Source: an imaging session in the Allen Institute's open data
# A still picture, a moving code: mouse visual cortex in front of unchanging stripes

A mouse faces a screen of motionless stripes. One might expect its primary visual cortex (V1) to respond when they appear and then adapt into silence, and the average neuron seems to do so. Yet in this animal about four neurons in ten took part in a signal that lasted as long as the picture stood there.

How they did so depended on which way the stripes ran. Horizontal stripes held one group of cells active. Vertical stripes drove a population whose active members changed abruptly, across depths together, while nothing changed on the screen. These cells form a ring, and the likeliest reading is that they report where the stripes fall on a retina that moves from side to side. When the animal was quiet, bouts of a 3 Hz rhythm repeatedly cut this lasting signal to a third of its strength between bouts, yet left the response to a new picture nearly intact.

## The circuit and the experiment

V1 receives the retinal image through the thalamus, mainly in layer 4, and passes it up to layers 2 and 3. Many of its neurons prefer edges of one orientation. Those called simple cells also care about spatial phase, meaning where the light and dark bars fall within their small patch of the visual field. Complex cells respond to the orientation wherever the bars fall.

The recording follows 3,278 neurons for an hour in one adult female mouse. They lay in eight planes, 56 to 321 µm deep, under a square of V1 400 µm wide. Judged by depth, this runs from the bottom of layer 1 to about layer 4. The calcium indicator jGCaMP8s, concentrated in cell bodies, was sampled about 11 times a second. It was expressed across neuron types, so excitatory and inhibitory cells are mixed.

The mouse was at the first operant stage of a change-detection task (Groblewski and colleagues, 2020). A static, full-screen grating stays on until it turns by 90°, and a prompt lick earns water. In the published protocol, early licks postpone the change, and a few changes bring free water. There were 305 changes, a median of 9 s apart, with no blank between them. The two orientations alternated, and each came unpredictably in two versions, here called A and B, rotated by 180° so that black and white should swap places. I call the orientations horizontal and vertical following the usual convention for the logged angles.

Licks were available, but eye position, pupil size and running were not. The cortex supplied its own index of state: a group of 165 neurons, few of them strongly tuned to the gratings, rose and fell together. I call their high periods active (30% of the hour) and their low periods quiet (57%). They probably follow running or arousal. All numbers below come from this one session.

## 1. Horizontal stripes hold their cells without fading

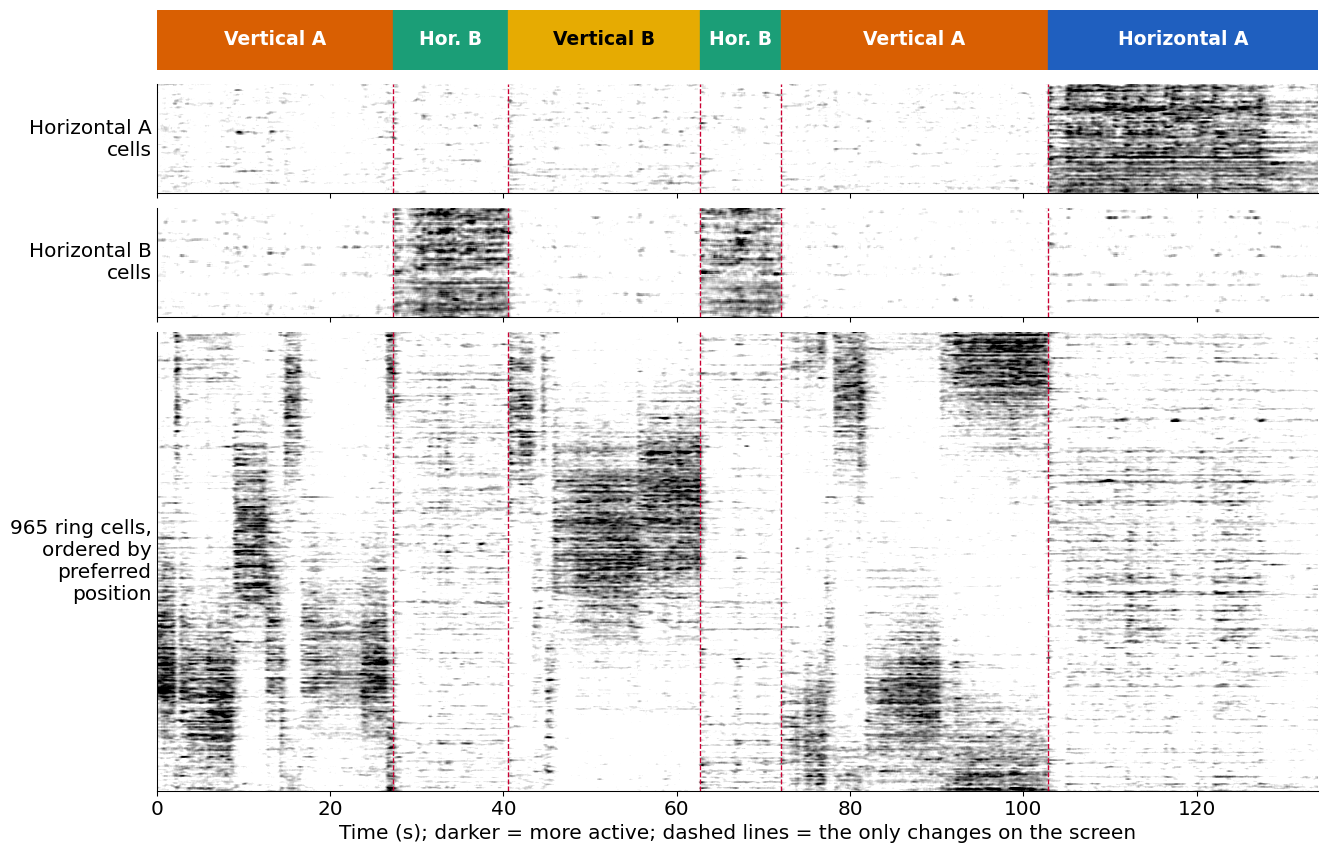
Changes of grating excited 57% of the neurons. Mean activity was back at its earlier level within a second and dipped slightly below it for a few more. That average hides an exchange, in which the cells of the old grating fall silent and those of the new one take their place.

The upper two bands of the figure show this for horizontal gratings. Version A kept 313 neurons clearly active and version B kept 243, with 65 belonging to both groups. On separate test trials, the typical member gave the reversed version only 8–20% of its response to the preferred one. One second of population activity, taken five seconds after the change, identified the version in all 152 presentations tested.

The groups did not tire. In the 29 horizontal presentations that lasted over 15 s, their fluorescence was raised by 17% at 2–5 s and by 21% at 12–15 s, and within a given state it stayed level. One grating stayed for 44 s, and its cells were as active at the end as at the start.

This is how simple cells should behave: swapping black and white turns a cell's best stimulus into its worst. What keeps them going is less clear. Sustained thalamic input could do it, perhaps refreshed by tiny eye movements.

## 2. Vertical stripes light up one sector of a ring

The lowest band of the figure shows something quite different. Under a vertical grating, one set of cells fires for a few seconds, stops, and gives way to another. The sets overlap in a fixed circular order, each sharing members with its two neighbours. At any moment the population therefore has a position on a ring. The ring is an order of preferences, not a shape in the tissue.

For 965 neurons, 29% of the total, this position explained more than a tenth of their variance during vertical gratings, even when it was read from cells in other planes. No neuron reached that level when the timing was displaced. A typical ring cell had one preferred sector, 105° wide out of 360°, and the preferences covered the circle almost evenly. Two separate halves of the population agreed on the current position to a median of 7°. The members were intermingled: neighbours 15–30 µm apart differed in preference by 86° on average, where 90° is random.

The position made 146 jumps larger than 45° with no change on the screen. The median jump was 97° and took about 0.4 s, a time probably lengthened by the indicator. While the position could be read, jumps came about 13 times a minute in the active state and 2.5 times a minute in the quiet state. They were not tied to licks.

Horizontal gratings produced almost nothing comparable. In the active state, the whole population's pattern broke abruptly 10.5 times a minute under vertical stripes and 0.4 times a minute under horizontal ones. That difference argues against movement of the brain under the microscope, which should not care about the stripes. The ring also survived full subtraction of the neuropil, the glow from surrounding fibres.

## 3. The ring probably tracks where the stripes fall on the retina

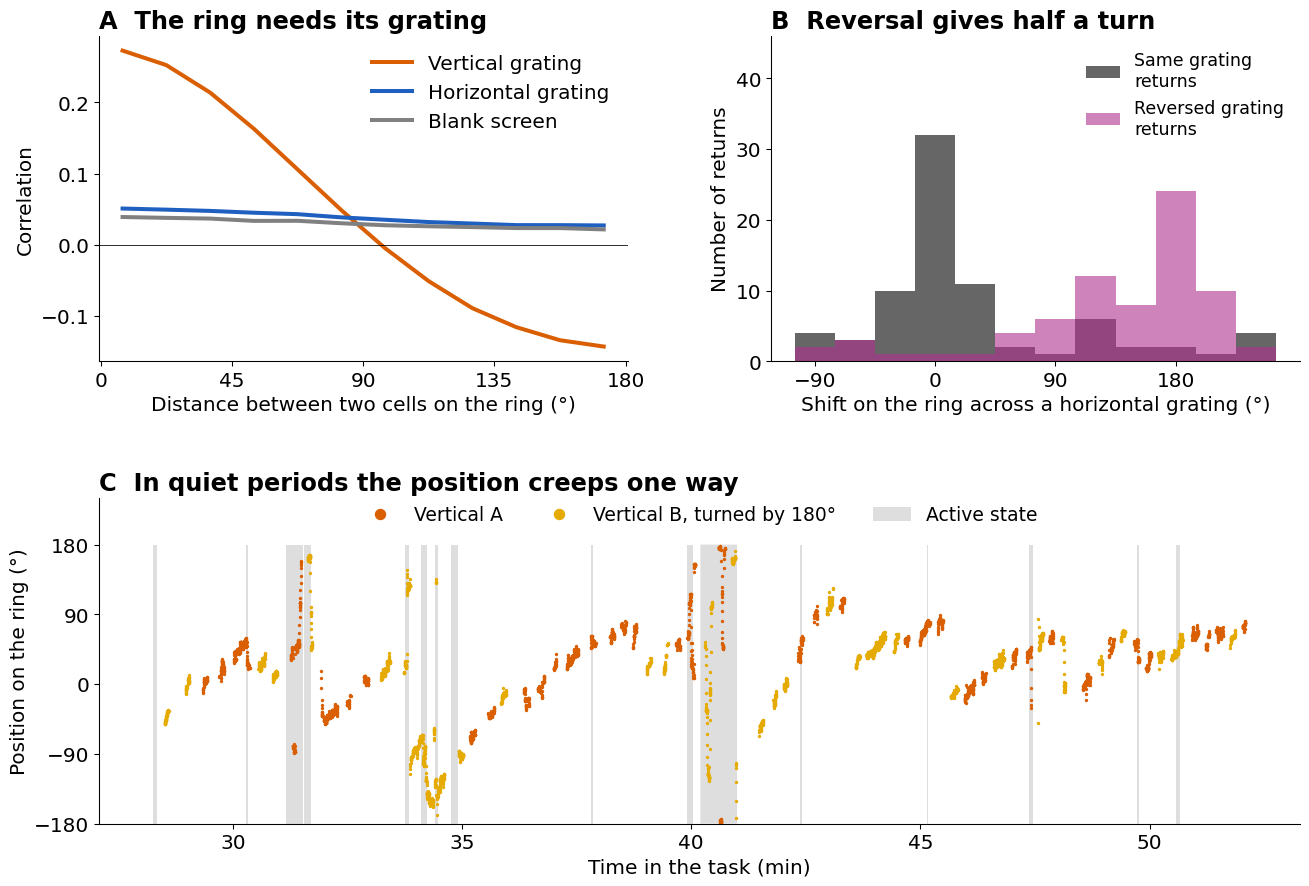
Head-fixed mice are known to make rapid eye movements, mainly horizontal ones (Meyer and colleagues, 2020). A sideways movement slides horizontal stripes along their own length and changes little. It carries vertical stripes across each receptive field, so that a new set of simple cells is driven. Because stripes repeat, a shift of one full cycle restores the first set, which would explain why the order is circular.

This account makes a prediction. If the eye stays put while a horizontal grating intervenes, the same vertical grating should bring back the same position, and the reversed grating should bring back the opposite one. Rivalry between cell groups that tire in turn gives no reason to expect this.

The prediction held (panel B). Across gaps of about 9 s, the position shifted by an average of 0° when the same grating returned (78 cases) and by 165° when the reversed one did (74 cases). The population landed in the predicted half of the ring 80% of the time. It did so in 85% of cases after quiet gaps and in 66% after active ones, when unseen jumps should be more common.

Once version B is turned by half a circle, the two vertical gratings trace a single path (panel C), and that path holds a surprise. In quiet periods the position crept steadily in one direction. It moved that way in 65 of 72 quiet presentations without jumps, at a median of 1.5° of the ring per second. The creep carried on from one presentation to the next for minutes, interrupted by setbacks. My guess is that the eye slowly relaxes toward a resting position after each spell of movement.

The eye was not measured, so this remains an inference. Gaze would also have to favour some positions, since one second of activity still identified the vertical version in 78% of presentations, against 58% for guessing the commoner one. Nor was the horizontal code perfectly fixed. Its pattern correlated at 0.84 between earlier parts of the session, but only at about 0.7 with the last eight minutes, although the imaged planes drifted less than 1 µm in depth.

## 4. Cells act together mainly when their grating is present

Ring cells with similar preferences correlated at 0.26 under a vertical grating, and cells on opposite sides at −0.14 (panel A above). An observer who knew only the screen would call this shared noise and might infer assemblies that inhibit one another.

But the structure nearly vanished with the grating. Under horizontal stripes the same pairs correlated at 0.05 and 0.03. In the 20 s without a grating at each end of the session, they correlated at 0.04 and 0.02. The horizontal groups showed a weaker form of this. Their members correlated at 0.13–0.14 under their own grating, or 0.06 within the active state, and at 0.01–0.02 in the blank periods, which were largely active. Activity without a stimulus thus carried only a faint trace of the evoked groups, although 40 s is too short to exclude rare replays. Most of this shared variability probably comes from a common input that shifts in position and strength.

Suppression was slight. With the population on the far side of the ring, 79% of ring cells were less active than under horizontal stripes. But the typical drop was 3% in fluorescence, against a rise of 20% in the preferred sector, and part of it probably reflects weak excitation by horizontal stripes. Against each cell's less effective horizontal version, or against the blank screen, the share was only 62%. This is weak support for the classical push-pull account of simple cells, in which reversed contrast removes excitation and adds inhibition, and calcium cannot separate the two. Cells suppressed by every grating were rare: 27, under 1%, were clearly more active in both blank periods than under any of the four, and a looser criterion gives a few per cent.

## 5. The lasting signal partly builds up, and is strongest at depth

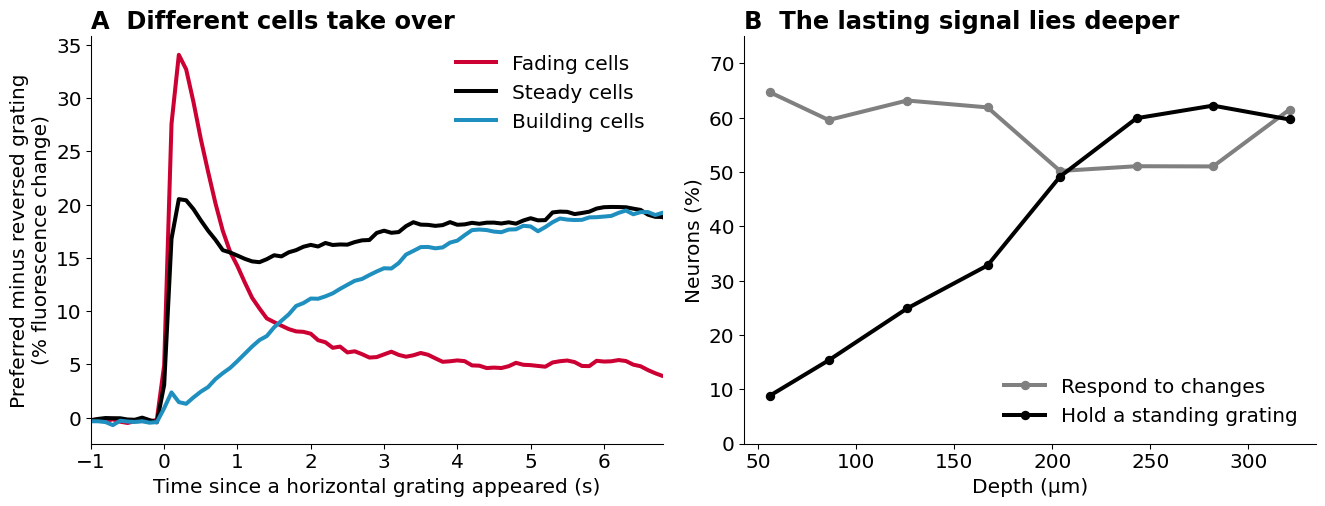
Even under horizontal stripes, the cells that announce a grating are only partly those that maintain it. Among neurons that told the two versions apart, 154 responded at once and faded to about a fifth of their early response. Another 289 held roughly steady. The largest group, 336 cells, barely distinguished the versions at first and then built up for about six seconds, reaching half strength at 1.7 s. The borders between these kinds are conventions, but their time courses held on separate trials (panel A). The population's early and late patterns correlated at only 0.46, although each repeated itself at above 0.9.

A slow indicator is an unlikely cause, because the building cells lost half their signal within about 0.3 s when their grating left. Licking and recovery of arousal are unlikely too, since the build-up was just as clear in active trials without licks. One possible mechanism is that the burst at each change recruits inhibition, which wanes and gradually releases these cells. Slowly strengthening excitation would look the same.

Depth mattered greatly (panel B). Altogether 42% of neurons belonged to the ring or to a horizontal group. They made up 19% of cells above 150 µm and 61% of cells below 230 µm. The brief response to a change had no such gradient, at 62% and 54%. Signal quality explains only part of the difference: among the third of cells with the cleanest signals, the shares were still 47% and 76%.

Superficial cells were selective too, and together they still identified the horizontal version after five seconds in 99% of presentations. But their responses faded further. Among cells excited by the arrival of a horizontal grating, the typical superficial one kept about a fifth of its response at 4–7 s, and the typical deep one about half. Cells near the thalamic input layer thus tend to hold the picture, while those above report it mainly when it is new. Stronger adaptation or surround suppression in the upper layers could produce this, but neither was tested.

## 6. The picture dims during a 3 Hz rhythm

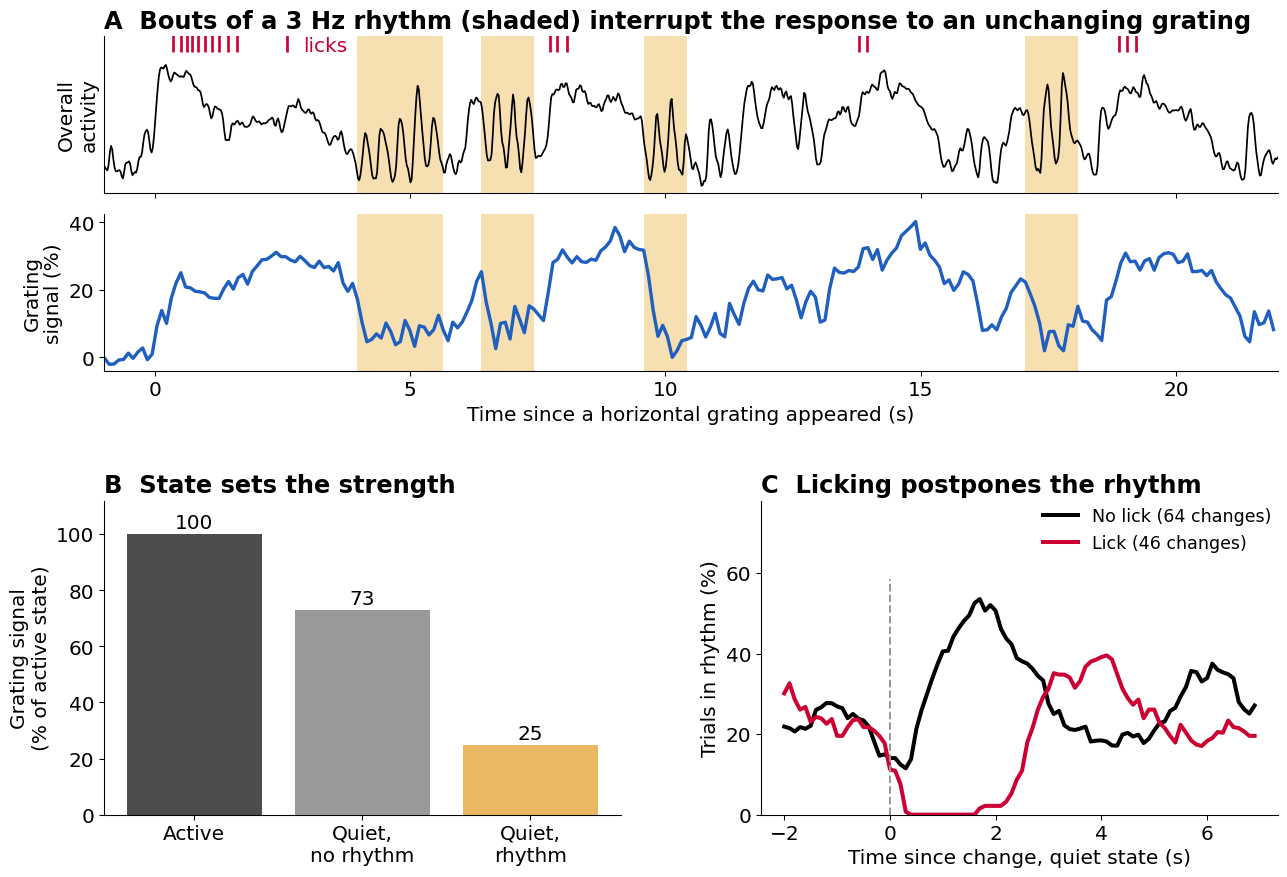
In the quiet state all imaged depths fell into bouts of rhythmic activity at 3.2 Hz. There were 355 bouts, typically 1.3 s long. They filled 23% of quiet time and 0.1% of active time. The rhythm was clear in cell bodies and in the neuropil, which supplies the upper trace in panel A. Cells rose and fell nearly in step, more strongly at depth, which is not what a shaking image would produce.

The standing picture weakened as bouts began. Take the grating signal to be the lead of the matching horizontal group over the other one. Relative to the active state, it was 73% in quiet periods without the rhythm and 25% during bouts (panel B). It fell during bouts in all 84 presentations that allowed a direct comparison, and the ring shrank by a similar amount. The picture was not erased, however. The whole population still gave the horizontal version correctly in over 99% of moments within bouts.

Events shifted the timing of the rhythm (panel C, from the first 41 minutes). When a quiet mouse let a change pass, the chance of a bout doubled, from 24% beforehand to 48% one to two seconds later. When it licked, that chance fell to 1%, and the rhythm came back at about three seconds. Reward is probably not needed for this. In 90 spontaneous licking episodes that broke into quiet periods, the rhythm fell from 30% to 1% of the time, and under horizontal stripes the grating signal nearly doubled.

Other work describes visually evoked 3–5 Hz oscillations that make mouse V1 neurons less responsive (Einstein and colleagues, 2017) and ties such rhythms to the visual thalamus (Nestvogel and McCormick, 2022). Running is known to make V1 responses more sustained (Horrocks and colleagues, 2024). The probable mechanism here is a thalamus that alternates between steady relay and rhythmic bursting, with the arousal that accompanies a lick restoring steady relay.

## 7. V1 registers the changes that the mouse ignores

The mouse performed modestly. In the first 41 minutes it licked within a second of 38% of 185 changes, against about 11% expected from its spontaneous licking. Its typical reaction took 0.44 s. It then largely stopped, answering 7 of the last 120 changes.

The cortex did not stop. Activity at 0.1–0.2 s revealed 302 of the 305 changes, including 224 of the 227 that drew no prompt lick, with no false alarms in the moments just before them. It also told which version had arrived for all 152 horizontal gratings, something earlier activity could not predict. The grating-specific part of this response was no stronger on hits than on misses. The overall burst was 17% larger on hits, a small difference that could reflect arousal or preparation to move.

More surprisingly, the states that so strongly scaled the standing picture did not predict detection. While the mouse was still working, it answered 34% of changes in the active state and 37% in the quiet state. It answered 13 of 35 changes that arrived during the rhythm and 24 of 72 that arrived in quiet periods without it. These samples could hide a modest effect. But the grating-specific response to a change arriving during the rhythm kept about 90% of its usual quiet strength, and 80% of its active strength, so a new picture evidently breaks through. In the last ten minutes the cortex was active 54% of the time, yet the mouse answered only 2 of 61 changes.

At this early stage of training, misses therefore probably arise from motivation, or from a weak link between seeing and licking beyond V1. The ring suggests one difficulty the learner may face. In the active state, presumed eye movements shift the responding cells about every five seconds under vertical stripes, more often than the task changes the picture. Circuits that read V1 would have to learn which of these replacements are worth a lick. One cue is available to them: a jump brought only about a third of the overall burst that followed a real change.

